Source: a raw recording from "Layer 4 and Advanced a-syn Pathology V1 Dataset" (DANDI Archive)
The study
Alpha-synuclein preformed fibrils, which seed Lewy-like aggregates, were injected into mouse primary visual cortex (V1), and neuronal calcium was imaged there in vivo months later. One set follows layer 4 (Scnn1a-Cre:GCaMP8s mice, 3-6 months); this set covers an advanced stage (Thy1-jRGECO1a mice, 11-13 months).

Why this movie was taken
It is one of many runs, not chosen for its content, and may be uneventful. Live Thy1-jRGECO1a mouse 1163, V1, 12 months after injection; fibrils or control is not stated. Spontaneous run, no visual stimulus indicated. Two-photon imaging of jRGECO1a, a red calcium indicator in excitatory neurons, brighter when they fire; it does not label aggregates. Left: fluorescence, fixed contrast. Right: same field, dF/F above each pixel's 30th percentile, black 0% to white +51%; fine speckle is noise, embossed edges are tissue motion. Clip 0-59.6 s, 150 frames, 0.4 s apart (10 Hz, 4 raw frames averaged; raw frames 1523-2122 of 3000). Rigidly aligned (shifts up to 6 px) and smoothed in time and space, so brief or small events are blurred. No bleaching correction. Scale not recorded; no structures labelled; view may be rotated or mirrored.

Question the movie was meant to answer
Does fluorescence change during this spontaneous run, and if so where, when, and in one place or several together?

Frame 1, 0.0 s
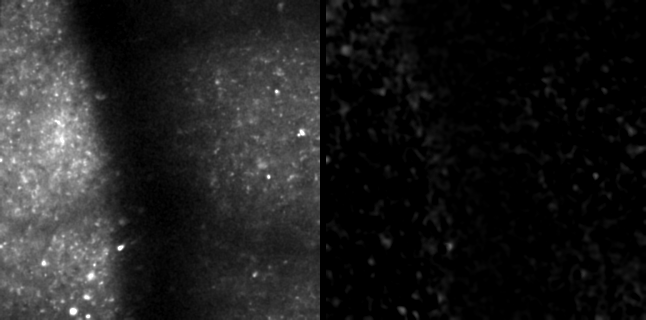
The tissue is a patch of living V1 in which excitatory neurons, mostly pyramidal cells in Thy1 lines, carry jRGECO1a. When such a neuron fires, calcium enters through voltage-gated channels and the indicator brightens within tens of milliseconds, then fades over several hundred as calcium is pumped out. Dendrites, spines and axons carry the same sensor, so shared synaptic drive can lift the whole neuropil together. With no stimulus indicated, any change here should come from ongoing cortical activity, shaped by arousal and movement. The study asks whether long-standing synuclein pathology alters that activity, but this animal's treatment is not stated and aggregates are unlabelled.

The circuit starts quiet: dF/F is near baseline on both sides, with only faint scattered flecks close to noise and no coordinated rise. The labelled tissue is fine-grained neuropil with few clear cell bodies, split by a broad dark band that is probably a large blood vessel, either in the plane or shadowing it from above. The few very bright, compact spots show little dF/F, so their brightness does not mean firing; they could be processes or small somata, or indicator or lipofuscin held in lysosomes, which is common in ageing neurons expressing red GECIs.

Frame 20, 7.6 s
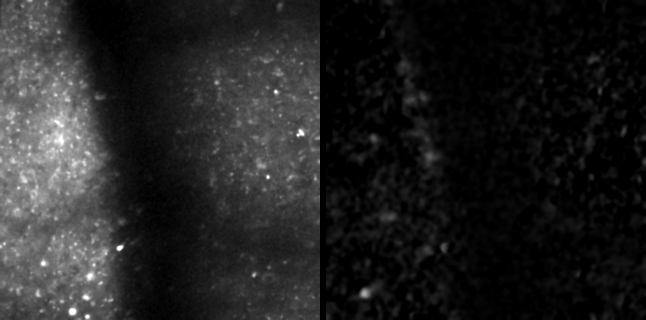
The neuropil now shows weak, intermittent activity rather than a sustained rise. Diffuse jRGECO1a signal lifts slightly on both sides of the dark band near 1.2 s, mainly on the dimmer side at 2.4 s and in part of the brighter side at 4.0 s, then on both again at 5.2 s before falling almost to baseline by 6.4 s. Brief synaptic drive shared by many dendrites and axons could do this, sometimes locally and sometimes across the field, but the changes are so small that slight axial brain movement remains a rival explanation.

Compact sites stand out more clearly: two in the dimmer neuropil at 5.2 s, largely gone by 6.4 s, and another among the bright bodies on the opposite side at 7.6 s. These are probably calcium transients in single processes or small somata, active at different times. The faint strip along the band's edge and the rim around the bright body there persist, favouring tissue or vessel-wall movement over firing.

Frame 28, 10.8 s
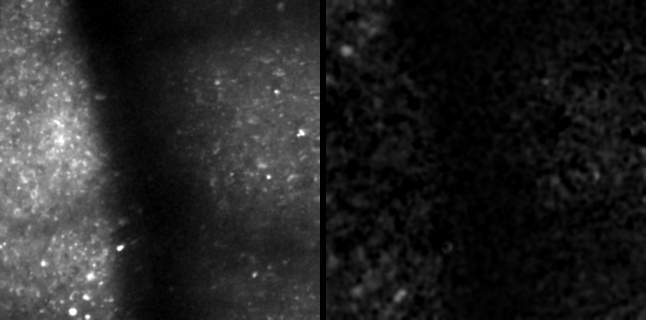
The neuropil keeps producing brief, weak activity, with individual sites firing out of step with it. Diffuse jRGECO1a signal lifts at 8.0-8.4 s, by about 4% on the brighter side of the dark band and less across it, thins through 9.6 s, drops almost to baseline at 10.4 s, then rises faintly on both sides at 10.8 s. Shared synaptic drive waxing and waning would explain this, but so broad and small a change could still be axial movement.

One compact site far from the bright bodies is better evidence of firing: it is brightest at 8.4 s, dims by 9.2-9.6 s, and is bright again at 10.4 s while its surroundings are nearly silent. It is probably a small soma or process with two calcium transients. The site active at 7.6 s fades by 8.8 s, and another nearby lights up at 10.8 s.

The strip along the band, previously described as persistent, fades just as the neuropil lifts at 10.8 s, still favouring tissue or vessel-wall movement.

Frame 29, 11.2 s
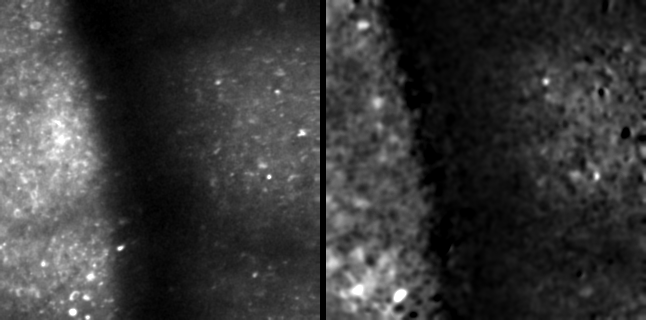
The V1 network now enters its strongest coordinated event so far. Within 0.4 s, jRGECO1a signal rises through the neuropil on both sides of the dark band and most strongly around the bright bodies. The faint lift at 10.8 s is small enough to be this same rise blurred backward by the temporal smoothing, so the onset is sharp and probably lies between those two frames. Shared excitatory input, perhaps tied to arousal or movement, would recruit many dendrites and axons together like this.

Single cells join in. The site among the bright bodies that first showed at 10.8 s becomes intense and appears as a small ring in raw fluorescence, as expected of a firing soma whose nucleus excludes the indicator. A second ring lights up far from it, while the compact site near that one at 10.8 s has faded, so recruitment is not uniform.

The tissue also moves: pits appear beside static bright spots and the band's edge darkens. Axial shift may therefore add to the diffuse rise, but explains the selective rings less well.

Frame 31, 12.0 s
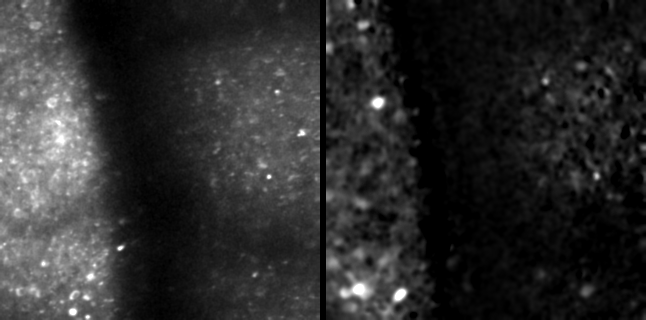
The coordinated event peaks and breaks up within 0.8 s, leaving single cells active after the shared drive fades. Neuropil jRGECO1a signal peaks at 11.6 s, nearly 19% above baseline on the brighter side of the dark band, and by 12.0 s both sides have fallen to about half their peak or less. Synaptic input to many dendrites and axons has probably ended.

The somata follow their own timing. One well away from the bright bodies, less than halfway up at 11.2 s, keeps brightening through 12.0 s and now shows as a ring in raw fluorescence, so it probably fired late or in a sustained burst. Near the bright bodies, one site swells and a neighbour joins it at 11.6 s; both stay bright at 12.0 s, as does the ring there. In Thy1-jRGECO1a mice the signal halves in roughly 110-180 ms once firing stops (PMC6181368), so continued spiking is the likelier reason, though slower clearance in these old cells is possible.

The dark band edge and several pits persist while the diffuse signal collapses, so the tissue apparently remains displaced. That weakens axial movement as the sole cause of the neuropil rise.

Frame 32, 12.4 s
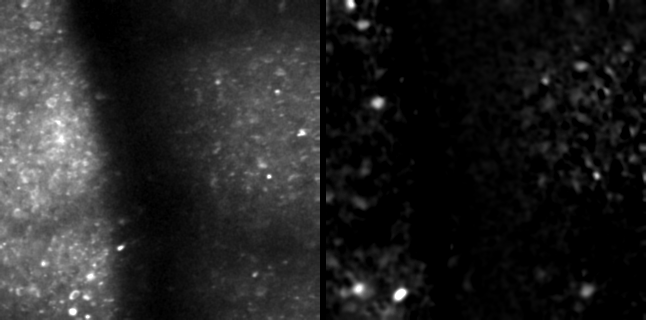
The coordinated event is ending: the shared drive has stopped, and calcium is cleared from the neuropil while some cells stay active. On the brighter side of the dark band, diffuse jRGECO1a signal falls almost to baseline within 0.4 s, leaving only a weak haze around the bright bodies. Thin dendrites and axons clear calcium quickly because they have much membrane for their volume, while larger somata usually lag.

The cells differ in how they recover. The late-firing soma starts to dim, and the swollen site near the bright bodies shrinks as its neighbour almost vanishes, so their spiking has probably stopped or slowed. The nearby ring stays intense, and a cell at the field's edge brightens from about 30 to 50% above its surroundings, suggesting continued or new firing there. Across the band a fainter, soma-sized site far from the static spots is also still climbing. These three outlast the shared drive together.

Two sharper sites across the band hold their signal, but each sits beside a static bright spot in tissue that remains displaced, so they are weak evidence of activity, as is the fine-grained residue around them.

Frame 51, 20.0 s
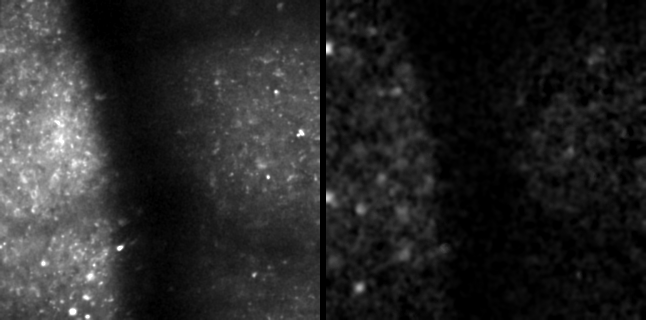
The V1 network returns to rest through smaller, intermittent bouts, with one cell firing on far longer than the rest. At 13.6 s jRGECO1a signal rises again on the brighter side of the dark band, while pits persist across the band, so this rebound may include movement. By 14.8 s the neuropil is quiet and the intense ring near the bright bodies has faded; its calcium has largely cleared. The cell at the field's edge, however, holds its signal until about 15.6 s. So long a plateau suggests sustained spiking, although alignment is least reliable there.

At 16.0 s a weak lift spans both sides, with several compact sites standing out on the brighter side. The late-firing soma brightens again, as does the previously swollen site near the bright bodies. With the pits now gone, shared synaptic drive re-exciting some of the same cells is the likelier explanation.

The neuropil is then almost silent at 17.6 and 18.8 s, although the site near the bright bodies recovers slightly, suggesting sparse local firing. The lift on both sides at 20.0 s is probably another weak network bout, but slight axial movement could also produce it.

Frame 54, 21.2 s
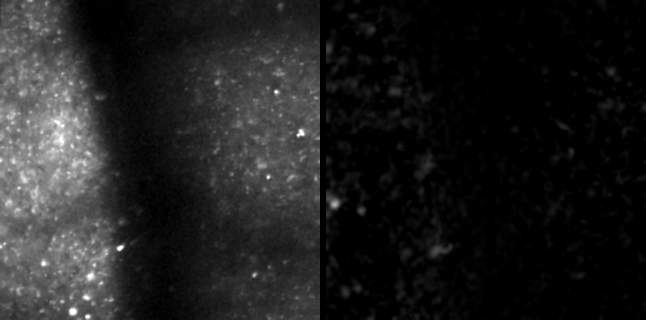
The weak network bout at 20.0 s ends within about a second, and a few cells or processes outlast it. Diffuse jRGECO1a signal is still slightly raised on both sides of the dark band at 20.4 s, falls sharply by 20.8 s and is almost gone at 21.2 s, as if shared synaptic drive had stopped and thin processes had cleared their calcium. Slight axial movement could still contribute to so even a change.

The compact sites are staggered, which favours real local firing. One near the band strengthens as the neuropil weakens at 20.4 s, then is nearly gone by 21.2 s. A round site farther from the band holds through 20.4 s and then decays. At the field's edge, signal passes from one spot to its inner neighbour by 21.2 s, perhaps two adjacent structures active in turn, though alignment is least reliable there. The curved signal around the static bright body at the band's edge probably reflects movement.

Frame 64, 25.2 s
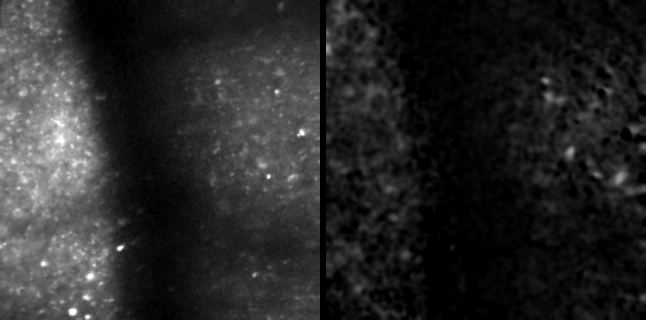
The V1 network passes from near-complete silence into another coordinated bout. At 22.0 and 22.4 s jRGECO1a signal is almost at baseline, apart from spots such as the one fixed at the band's edge, probably vessel-wall or tissue displacement. By 23.2 s the neuropil rises patchily on both sides, then strengthens through 24.4 s, mainly on the brighter side. This gradual build-up suggests growing shared synaptic drive.

Individual sites follow different time courses. Near the bright bodies, one brightens at 23.2 s, a neighbour joins by 24.0 s and outlasts it at 24.4 s, and both are gone by 25.2 s: brief, staggered firing. Across the band, one site stays active from 23.2 s and weakens by 25.2 s, suggesting sustained spiking; a second builds more slowly.

At 25.2 s raw detail smears and pits appear beside static bright spots, so the tissue is moving. The new spots there are therefore uncertain. The rise preceding visible movement would fit arousal before a body movement, but behaviour is not shown.

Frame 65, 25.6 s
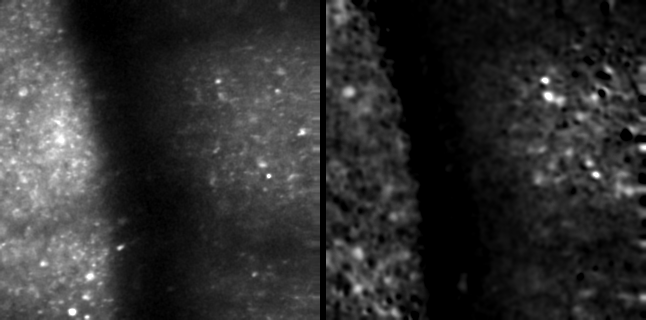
Brain movement now dominates, so little of this sudden change can safely be read as firing. Across the dimmer neuropil, bright sites and deep pits appear side by side within 0.4 s, and some static bright spots dim while another next to them brightens. Structures leaving and entering the focal plane would do this; a shared calcium rise would not. The dark band shifts too: its margin next to the brighter neuropil falls about 11% below baseline while the opposite margin rises about 15%. The band therefore moves toward the brighter side, and by more than the tissue beside it, as the shadow of an overlying vessel would if the brain tilted or moved in depth.

Two neighbouring sites in the dimmer neuropil, already faint at 25.2 s, intensify sharply, but one sits on a static bright spot, so displacement may account for it. Two other sites seen at 25.2 s fade or break up, supporting the doubt about them. The best candidate for firing is a round, soma-sized site on the brighter side, far from the bright bodies, which rises well above its mottled surroundings. Even so, a cell moving into focus could look the same.

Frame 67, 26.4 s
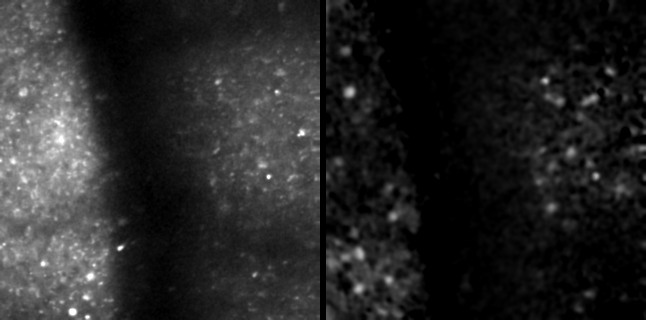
The tissue is settling back toward its usual position, and a few probably active cells now stand out from the movement. Displacement barely changes through 26.0 s. By 26.4 s most pits in the dimmer neuropil have shrunk or filled, and the two neighbouring sites that flared at 25.6 s have dimmed with them, so displacement probably explains much of their signal. The diffuse jRGECO1a signal falls in the same step, so its loss cannot be separated into calcium clearance and refocusing.

The round, soma-sized site far from the bright bodies stays bright while its mottled surroundings fade, which strengthens the case that it is a firing cell. Near the bright bodies, several compact sites persist in a weak haze, perhaps locally sustained activity. Across the band, one site strengthens and another, only faint at 26.0 s, becomes distinct as movement declines. These are plausible late calcium transients, though a few pits near the field's edge show that realignment is incomplete.

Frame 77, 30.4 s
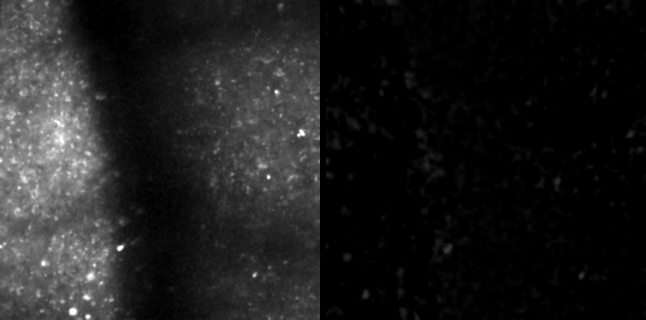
The V1 network falls silent as the movement ends, and a few neurons then fire ahead of and through another coordinated bout. By 27.2 s the diffuse jRGECO1a signal is almost at baseline on both sides, yet the round soma-sized site far from the bright bodies still glows and is gone only by 28.4 s. Outlasting the movement and then decaying smoothly, it was probably a firing cell.

A nearby soma, faint at 26.4 s, is bright by 27.2 s in quiet neuropil, peaks at 28.4 s as a ring in raw fluorescence, and fades between 29.2 and 30.4 s. That long signal suggests repeated spiking rather than one action potential. A cell across the band is bright from 27.6 to 28.4 s.

The neuropil lifts on both sides at 28.4 s without obvious pits, favouring shared synaptic drive, though slight axial movement remains possible. It lingers on the brighter side before near-silence returns at 30.4 s.

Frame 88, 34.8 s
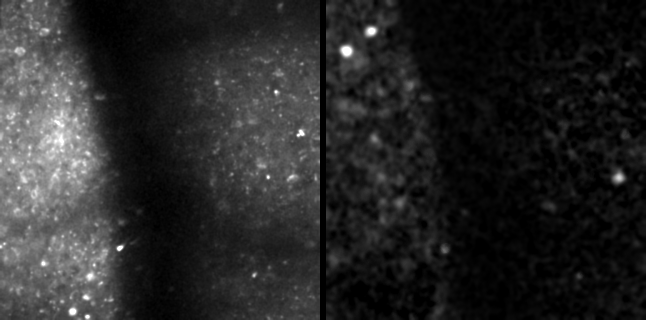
The V1 network moves from near-silence through a weak neuropil bout into strong firing by a few cells. At 31.2 s a compact site and faint haze appear near the bright bodies. By 32.0 s jRGECO1a signal lifts across the brighter side and only faintly across the band, probably shared synaptic drive, though slight axial movement could add to it.

As that lift falls away at 32.8 s, a soma far from the bright bodies brightens, in the place where one glowed at 28.4 s and so probably the same cell. It peaks at 33.2 s, dims by 34.0 s and is brighter still at 34.8 s, suggesting two separate bursts. A neighbouring soma, which had also been bright at 28.4 s, joins it from 34.4 s, and both appear as rings in raw fluorescence. Across the band, a curved cell or process follows a similar course, active at 32.8 s, faint by 33.6 s and strong again at 34.4-34.8 s.

The neuropil rises with this second burst, but the area around the bright bodies stays quiet, unlike at 11.2 s. Different bouts therefore seem to recruit different local groups, and this pair seems to be recruited together. Static bright spots hold steady, so movement explains these intense sites poorly.

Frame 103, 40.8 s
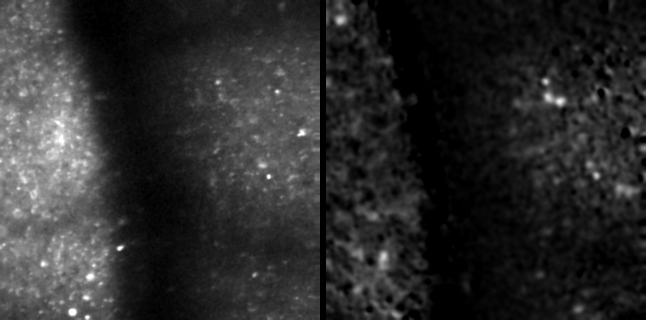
The V1 network completes its bout, falls quiet, then is disturbed again by brain movement. At 36.0 s shared drive probably spreads: neuropil jRGECO1a signal on the brighter side holds the level reached at 34.8 s while the dimmer side, lower then, climbs to meet it. A third soma joins the active pair, and a new site fires across the band as the curved cell fades. Most of this clears by 36.8 s.

In the lull, the pair's brighter soma stays detectable, and both brighten again at 40.0 s while the neuropil is almost silent. They probably keep firing locally without a field-wide bout. A weak lift peaking at 38.4 s, with two compact sites on the brighter side, is brief.

The band's edge brightens from 37.2-37.6 s, when firing is low. The opposite margin barely changes, so a shift of the whole band, from slow tissue drift, fits better than vessel narrowing. By 40.8 s the edge drops below baseline, with pits across the band, so the tissue has shifted. New sites there, one on a static spot, and near the bright bodies are uncertain. Unlike at 25 s, no clear neuropil build-up immediately precedes the movement.

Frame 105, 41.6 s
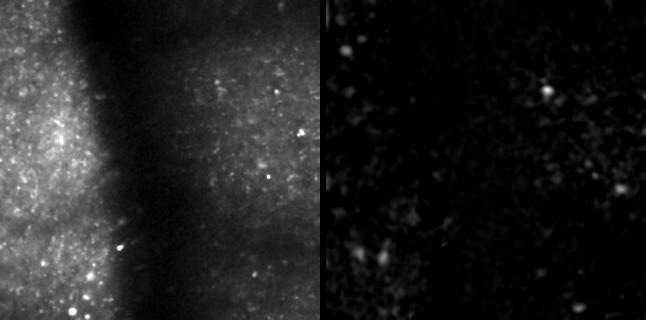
The tissue slides back into place and leaves a handful of probably active cells in otherwise quiet neuropil. Displacement eases at 41.2 s, and by 41.6 s the pits have gone. The diffuse jRGECO1a signal falls with them, so much of it was probably movement; calcium clearance cannot be separated out.

Across the dark band, the cluster of three sites fades: the one on a static bright spot and its neighbours dim as displaced structures should. In the same steps a single intense, round site rises between them, about a cell-width from the nearest. Local tissue shift is far smaller than that gap, so it was not simply carried there. The same spot was dark before the movement began, so this is probably one soma that starts firing around 41.2 s, or a different part of a cell in the cluster. Nearer the field's edge, a broad patch tightens into a compact site. Such survivors partly answer the doubt raised at 40.8 s.

Near the bright bodies, one site persists and its neighbour holds beside it, while far from them the brighter soma of the earlier pair emerges again by 41.6 s. With so little neuropil signal, this looks like sparse, local firing rather than a shared bout.

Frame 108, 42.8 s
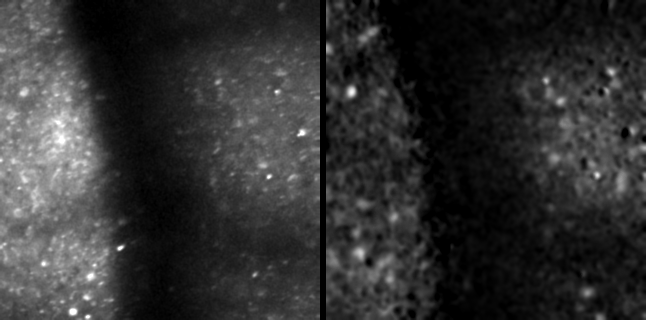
After a short lull, the V1 network probably enters another coordinated bout as the brain shifts again. At 42.0 s the neuropil is still nearly silent, and the paired sites near the bright bodies have dimmed. By 42.4 s diffuse jRGECO1a signal rises on both sides of the dark band, but pits appear beside static bright spots in the same step, so firing and displacement cannot be separated there. By 42.8 s those pits have barely changed while the neuropil keeps brightening on both sides, which favours shared synaptic drive on top of the shift.

A soma far from the bright bodies emerges at 42.4 s and strengthens at 42.8 s, appearing as a rounded body in raw fluorescence, so it was probably recruited. Across the band, the intense round site holds at 42.0 s, then fades by 42.8 s while its two small neighbours remain. Calcium clearance after its firing fits this, though defocus could contribute. The flare on a static spot there is probably movement.

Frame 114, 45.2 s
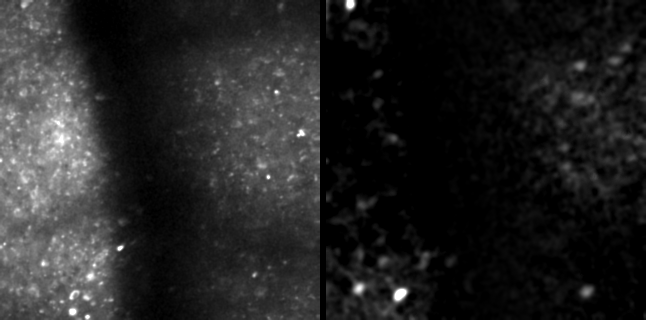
The network bout breaks up in two waves, and one neuron near the bright bodies fires strongly as the shared drive fades. Neuropil jRGECO1a signal peaks at 42.8-43.2 s, drops on both sides by 43.6 s, then recovers most of its height by 44.4 s, perhaps a second surge of input. By 45.2 s it collapses on the brighter side while a haze and a few compact sites remain across the dark band. The displaced static spot's flare vanishes in the same step, so refocusing probably adds to calcium clearance.

The firing cell appears at 44.4 s, is intense by 44.8 s and stronger at 45.2 s, as a ring in raw fluorescence. It lies where the ring was near 11-13 s and is probably the same soma. A neighbour brightens with it, and so does the cell at the field's edge that outlasted that earlier event; the soma-sized site across the band that had also joined then is bright again, already from 42.8 s. A small group may be firing together.

The soma called recruited at 42.8 s halves at 43.2 s, is nearly lost at 43.6 s and returns at 44.0-44.4 s. The tissue around it shifts away and back over the same frames, so changing focus now seems at least as likely as firing.

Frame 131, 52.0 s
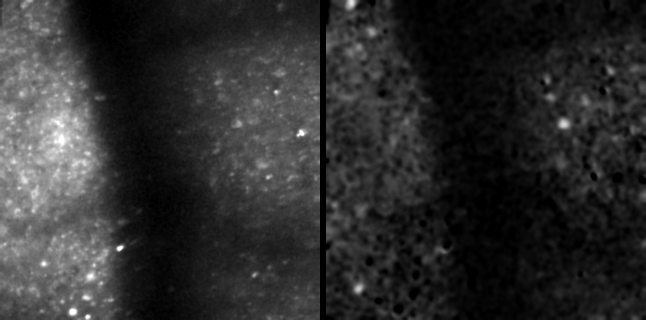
The V1 network passes through one more clear bout, rests, then lifts again as the brain shifts. The firing ring near the bright bodies dims by 46.4 s and is gone by 46.8-47.2 s, consistent with calcium clearance, then returns weakly at about 50 s. The edge cell that fired with it lasts much longer and stays raised to the end. The ring's neighbour weakens by 48.8 s but is distinct again at 52.0 s. Far from them, another probable soma is intense at 46.4-46.8 s and lost by 48.8 s. A bout on the brighter side follows its onset, peaking at 47.2 s at about 8% and already fading at 47.6 s; the dimmer side rises less and peaks slightly earlier.

During near-silence at 48.8-49.6 s, jRGECO1a signal rises as a strip along the dark band's edge. As before the movement at 40.8 s, only this margin brightens, so tissue drift is likelier than vessel narrowing or firing.

By 50.8 s the neuropil rises on both sides, and by 52.0 s the strip has faded amid widespread pits. Shared synaptic drive and displacement are mixed here. A rounded soma across the band, bright from 50.8 to 52.0 s, is the best firing candidate. It sits where cells flashed at 28.0 and 36.0 s without obvious movement, so it probably fired rather than merely moved into focus.

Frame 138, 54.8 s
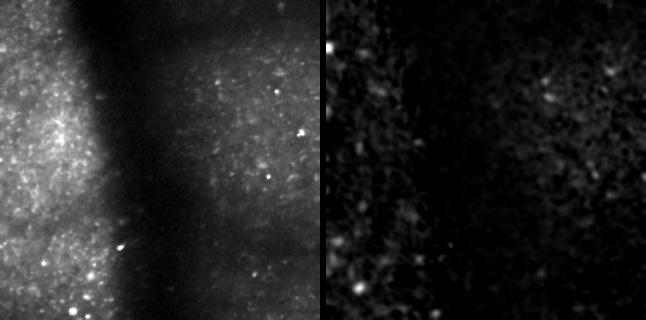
The V1 network probably reaches the peak of its bout at 52.4 s and then lets go in stages, with brain movement mixed in. Diffuse jRGECO1a signal jumps across the brighter side of the dark band, to about 14% above baseline, while the band's margin there turns sharply dark, as a shift of the band would do. Much of the brighter side stays raised at 52.8 s as the dimmer side falls, so shared synaptic drive may persist locally.

By 54.8 s the brighter neuropil has fallen to about half its level of 0.4 s earlier and is mostly quiet, yet a compact site near the bright bodies remains intense after dimming at 53.6 s and recovering by 54.4 s. Its neighbour peaks slightly earlier and fades, suggesting staggered firing. Across the band a second lift at 54.0-54.4 s is as strong as the first, with paired sites and pits in the pattern seen during the movement at 25.6 s. That points to displacement, although a further surge of drive may be mixed in.

The rounded soma favoured at 52.0 s fades in steps and is gone by 52.8 s. It decayed over about the same time at 28.4-29.2 s, when the tissue was steady, so this is what the end of a burst looks like in that cell, and firing remains the best explanation.

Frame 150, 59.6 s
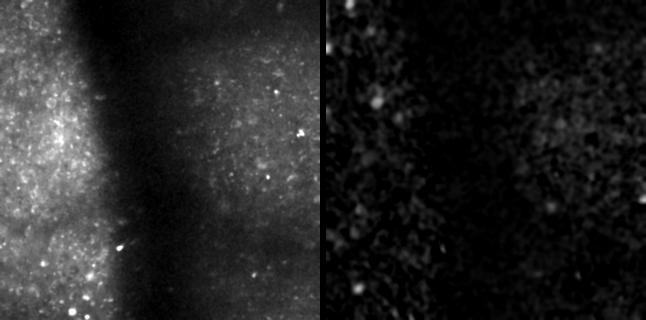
The V1 network ends the clip as it has run throughout, with brief, weak neuropil bouts and single cells on their own schedules. At 55.6 s the brighter side is almost silent and a strip lights up along the dark band's edge, as in earlier lulls. Neuropil jRGECO1a signal lifts on both sides at 56.4 s without clear pits, so shared synaptic drive is likely, though slight axial movement remains possible.

A cell near the bright bodies starts with that lift, forms a ring in raw fluorescence and is still intense at 57.2 s, when the lift has vanished on the brighter side; it then fades through 58.4 s. It lies where the rings were near 12 and 45 s, so it is probably the same soma. The field-edge cell and the soma-sized site across the band that joined it then fire with it again, and the edge cell again outlasts the others. Other compact sites across the band persist too, so activity there outlasts the lull opposite.

At 58.8 s a second lift coincides with the strip's loss and a few pits, mixing drive with displacement. One soma-sized site far from the bright bodies, where the late-firing soma of 12.0 s was, survives to 59.6 s as the neuropil falls, favouring local firing. The site that was intense at 54.8 s also reappears.

